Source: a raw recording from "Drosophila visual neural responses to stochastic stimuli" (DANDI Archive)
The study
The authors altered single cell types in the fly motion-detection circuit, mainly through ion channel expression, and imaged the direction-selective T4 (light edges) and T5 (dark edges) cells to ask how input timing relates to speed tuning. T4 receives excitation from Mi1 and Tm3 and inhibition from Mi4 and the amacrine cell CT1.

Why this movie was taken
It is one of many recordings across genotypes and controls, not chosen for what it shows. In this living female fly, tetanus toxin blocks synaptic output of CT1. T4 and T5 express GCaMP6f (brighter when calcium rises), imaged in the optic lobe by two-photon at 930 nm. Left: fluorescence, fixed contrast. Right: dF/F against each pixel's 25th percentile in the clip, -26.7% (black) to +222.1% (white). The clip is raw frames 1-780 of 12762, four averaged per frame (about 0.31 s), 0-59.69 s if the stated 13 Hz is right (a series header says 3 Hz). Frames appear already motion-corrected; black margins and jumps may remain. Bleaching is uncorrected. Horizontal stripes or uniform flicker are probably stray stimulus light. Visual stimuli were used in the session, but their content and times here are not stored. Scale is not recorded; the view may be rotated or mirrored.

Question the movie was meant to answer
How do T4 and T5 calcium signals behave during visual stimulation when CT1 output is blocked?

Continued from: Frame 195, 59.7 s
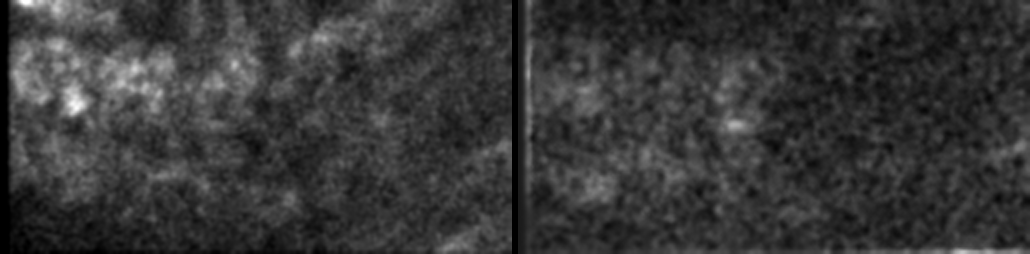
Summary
T4 and T5 compute motion direction by combining offset excitatory and inhibitory inputs column by column. In this fly, tetanus toxin should silence one inhibitory source, CT1, while Mi4 and other inhibition to T4 should remain. The strong local patches at 0.3-0.6 s were displaced tissue, but the whole neuropil also brightened by up to half and settled by about 2 s. One compact group with two parallel profiles then fired five times in nearly the same shape (17.5-17.8, 21.8, 34.2, 37.5 and 48.9-49.2 s). Other local events arose in the margin cluster (24-28 s), at the far upper end (30.2 and 33.5 s), at two levels at 49.8 s, and at lower sites at 42.8 and 52.0-53.8 s. From 58.2 s the margin-side half became active while the far half stayed quiet. Separately, most of the neuropil brightened by about 15-30% in brief steps (for example 7.7, 14.2, 16.3, 18.2, 28.6 and 55.4 s). These could be shared drive or brain movement in depth. Clear local events mostly faded within about a second if 13 Hz is right.

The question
Partly. With CT1 output blocked, T4/T5 still produce strong, fast, spatially confined calcium signals that end without accumulating. The clearest evidence is at 17.5-18.5 s, 21.5-22.8 s, 33.2-34.5 s, 48.9-49.5 s and 52.0-54.2 s. CT1 release is therefore not required to end these signals. Other flies on the same protocol, including two usable controls, respond in sweeps at about 10-13.5, 22-25.5, 33-36, 46-48 and after 58 s, and their faint background light steps up between alternate sweeps, as if bright and dark edges crossed the screen. A weaker background change of similar timing appears here. Visual drive is thus likely at 33.2-34.5 s and from 58.2 s, possible at 21.5-25.5 s, and doubtful for 17.5 s and 49-55 s, when controls were quiet. Strong local signals halve in about 0.3 s here and 0.3-0.6 s in those controls, so slower decay is not evident. Changes in amplitude, speed tuning or direction selectivity cannot be judged: the stimulus record is missing, few flies were compared, this tissue moves, T4 and T5 are not separated, and the frame rate is uncertain.

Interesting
1. This fly shows more activity outside the shared response periods (about 0.3% of the field on average) than two controls (about 0.01%); two other CT1-blocked flies lie between (0.05-0.08%). Lost CT1 inhibition could make T4/T5 fire more readily between stimuli. Confidence is low, since movement alone could produce much of this. More flies, motion-corrected in depth and recorded in darkness, would test it.

2. Activity handed over between neighbouring sites (33.5-34.2 s, 52.0-53.8 s). Confidence is high that different sites were active in turn; a moving edge is likely for the first, and uncertain for the second. Aligning events with the stimulus record and mapping receptive fields would decide.

3. The same parallel profiles fired five times while many neighbours stayed quiet, including when controls were silent. Confidence is high that they are the same structures, because outline and position match, but low for the cause. Tracking them through the full recording with repeated stimuli could show whether they follow the stimulus.

4. Separated levels brightened and dimmed together (49.8-50.2 s). They could be dendrites and terminals of the same columns. Confidence is low because the whole field brightened in the same step. Volumetric imaging with sparse or T4- and T5-specific labelling would decide.

